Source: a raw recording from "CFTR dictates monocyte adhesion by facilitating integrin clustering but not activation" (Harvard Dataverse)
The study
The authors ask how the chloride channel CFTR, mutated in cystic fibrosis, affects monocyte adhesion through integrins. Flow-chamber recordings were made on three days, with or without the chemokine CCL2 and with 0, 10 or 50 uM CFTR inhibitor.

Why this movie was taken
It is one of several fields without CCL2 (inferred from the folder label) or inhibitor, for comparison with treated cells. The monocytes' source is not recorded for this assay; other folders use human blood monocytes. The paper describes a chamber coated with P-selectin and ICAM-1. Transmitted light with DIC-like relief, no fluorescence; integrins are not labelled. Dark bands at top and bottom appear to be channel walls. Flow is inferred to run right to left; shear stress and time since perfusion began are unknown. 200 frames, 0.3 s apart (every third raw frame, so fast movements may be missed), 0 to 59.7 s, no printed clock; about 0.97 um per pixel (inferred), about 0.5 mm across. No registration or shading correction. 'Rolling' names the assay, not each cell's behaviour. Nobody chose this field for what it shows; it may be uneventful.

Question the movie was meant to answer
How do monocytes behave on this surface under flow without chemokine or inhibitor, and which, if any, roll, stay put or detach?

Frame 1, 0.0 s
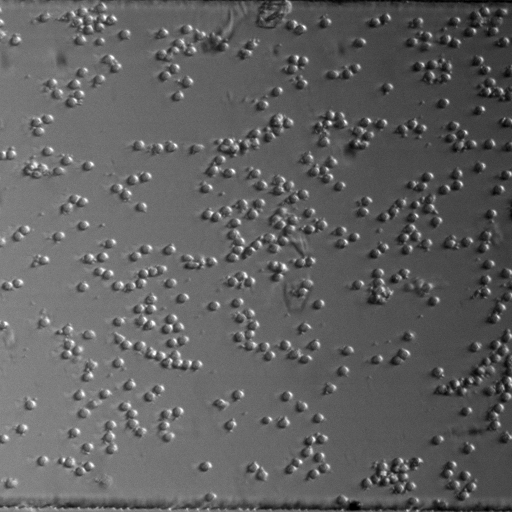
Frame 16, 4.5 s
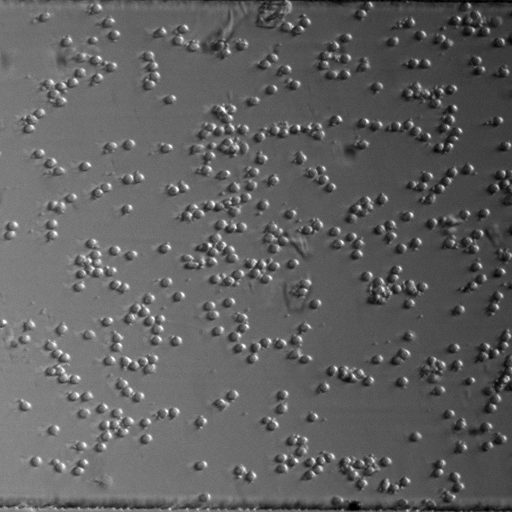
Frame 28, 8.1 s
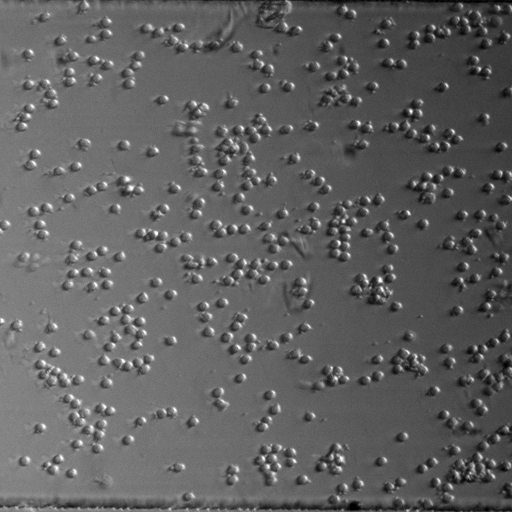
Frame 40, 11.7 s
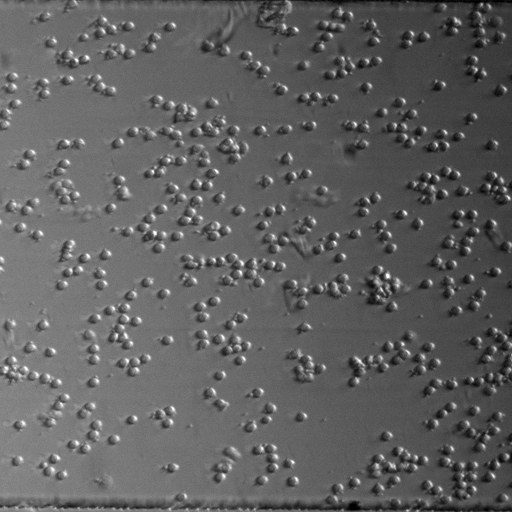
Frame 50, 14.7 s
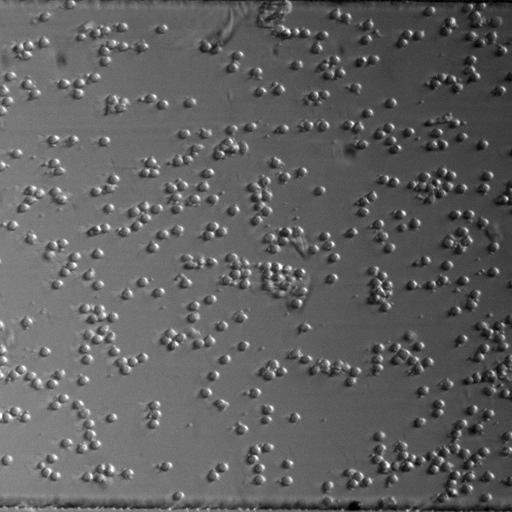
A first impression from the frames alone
A monocyte-sized body stays in one place while its relief fades to a flat, dim disk that other cells overlap. Seen: the body is present at 0.0 s and has not moved by 59.7 s. Through about 11.7 s it shows weak, cell-like relief. From about 13.5-16.8 s it looks like a smooth, low-contrast disk and remains so, while in-focus monocytes sit beside or across it (for example 51.6-56.1 s). The notes do not mention it. Inference: DIC-like relief reports optical path gradients, so a fading round outline could be a cell lysing or becoming permeable, flattening against the floor, or lifting out of focus. Flattening would contradict the statement that no cell visibly spread. A ghost would show that some of the 'held all minute' population is dead or dying. It could also be an object in another plane, with an apparent fade caused by overlapping cells early on. The reading comes from reduced contact sheets, so the fade is less certain than the fixed position.

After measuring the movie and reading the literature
One held monocyte probably flattens, not bursts
In a chamber with no added chemokine, 1 of 33 stationary white blood cells lost half its shading and widened over about 40 seconds without a measurable loss of optical bulk, which fits a cell spreading flat better than one bursting, although swelling cannot be ruled out.

What cannot be settled comes first: no viability dye, focus series or contact imaging exists here, so flattening and swelling at constant mass are not separable.

In this vehicle field most held bodies keep their crisp relief for the minute. 1 of 33 does not (0.44 of its starting relief; median 0.96). At the start it is a compact core with a faint upstream rim. Over roughly 8 to 40 s the relief dissolves and a broader, smooth disc remains in the same place. Relief SD falls from 33 to about 15; adjacent held cells change little. In 92 frames without close neighbours the fade persists, peak-to-peak 171 to 77. The fade is visible in single frames, so medians or projection did not produce it; keeping every third frame cannot make a 30 s trend; 8-bit clipping was not measured. The observation is right, though gradual rather than abrupt.

DIC relief reports optical-path gradients, so its first moment estimates total optical path. A flattened cell keeps it, a leaky ghost loses it, as synthetic cells confirm. The target shows no loss with masking, 16,200 to 17,700. Against this, an unmasked tight mask fell 25%, a control varied by about 25%, and the one CCL2 cell measured lost about 20%. So a large leak is unlikely; a small one is not excluded.

Other movies: with CCL2, 4 cells verified by eye make the same transition (6 of 189 held below 0.65), and pale wide or elongated cells are present from the start. Without CCL2, field 2 has one clear case and field 5 a possible one, both in fields with a general fade. Field 3, apparently the same spot, has no body there. The faded fraction is about 3% with CCL2 and in this field, so these counts give no evidence that CCL2 raises it.

My reading (about 70%): a held leukocyte flattening on the floor. Swelling death is next (about 18%). This one cell weakens the statement that no cell visibly spread; it says nothing about the other 32 held bodies. The cause is untested: P-selectin signalling to calcium and beta2 integrins without chemokine is reported in neutrophils. The nearest paper opened shows human monocytes spreading on fibronectin; only the surface and the absence of added chemokine are left as new. The source paper could not be opened; its record does not mention this.

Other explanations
1) Swelling or ballooning death (oncosis, pyroptosis) before leak, about 18%: also widens, fades and keeps optical mass (simulation 1157 v 1161). Not excluded. Against, weakly: no blebs, bursting or detachment seen.
2) Lysed or leaky ghost, about 7%: predicts a large fall in the proxy (465 v 1161 at 40% mass); the target shows none when masked, but a partial leak under about 25% is not resolved.
3) Lifting out of focus, about 3%: nearly conserves the proxy (1042), but the body stays fixed in flow while neighbours stay sharp.
4) Object on another plane with a fade made by overlap, about 1%: 92 clean frames still show the fade.
5) Global focus or shading drift, about 1% here (median held 0.96); it does matter in NA fields 2 and 5 (medians 0.79, 0.90).

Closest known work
Nearest: PMC4528201 (opened, passages): human monocytes on fibronectin by interference reflection; uninfected cells 'quickly began to spread'. Same: monocyte flattening over time. Differs: fibronectin, VLA4, spreading measured in a separate chamber from the flow assay. What is left as new: only a single-cell example on P-selectin/ICAM-1 without added chemokine, by DIC, if it is spreading.
PMC9692129 (opened, passages): neutrophils on P-selectin with or without ICAM-1 under flow activate beta2 integrins within minutes; no shape change measured in the passages read.
PMC5291781 (opened, passages): P-selectin triggers calcium flux in firmly adhered neutrophils without chemokine, delay about 75-100 s.
PMC13685610 (opened, passages): same group; actin cortex and clustering.
PMC9025114 (opened, passages): review of selectin signalling in neutrophils.
PMC6527389 (abstract only): T cells on ICAM-1 crawl upstream after adhesion.

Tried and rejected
Automatic area by threshold failed once the disc split into two lobes. A first-moment script crashed before its clipping check ran, so 8-bit clipping of the early core was not measured; clipping would lower the early moment and could hide some loss (the target's range in a check is 171 of 255 grey levels). Unmasked moments include part of the doublet or cut the disc. A second suspect at left (91,336) only widened mildly: SD 20->18, proxy 16,074->15,374. Scan ratios below 0.3 were taken as departures; the remaining counts still mix in departures and re-occupation and are not a spreading rate. CCL2 v vehicle not tested: one CCL2 field, unknown perfusion time, and by the scan 6 of 189 held faded v 1 of 33 here, the same fraction (3%). The optical-mass test was not run on the NA field 2 case or on three of the four CCL2 cases with usable result.

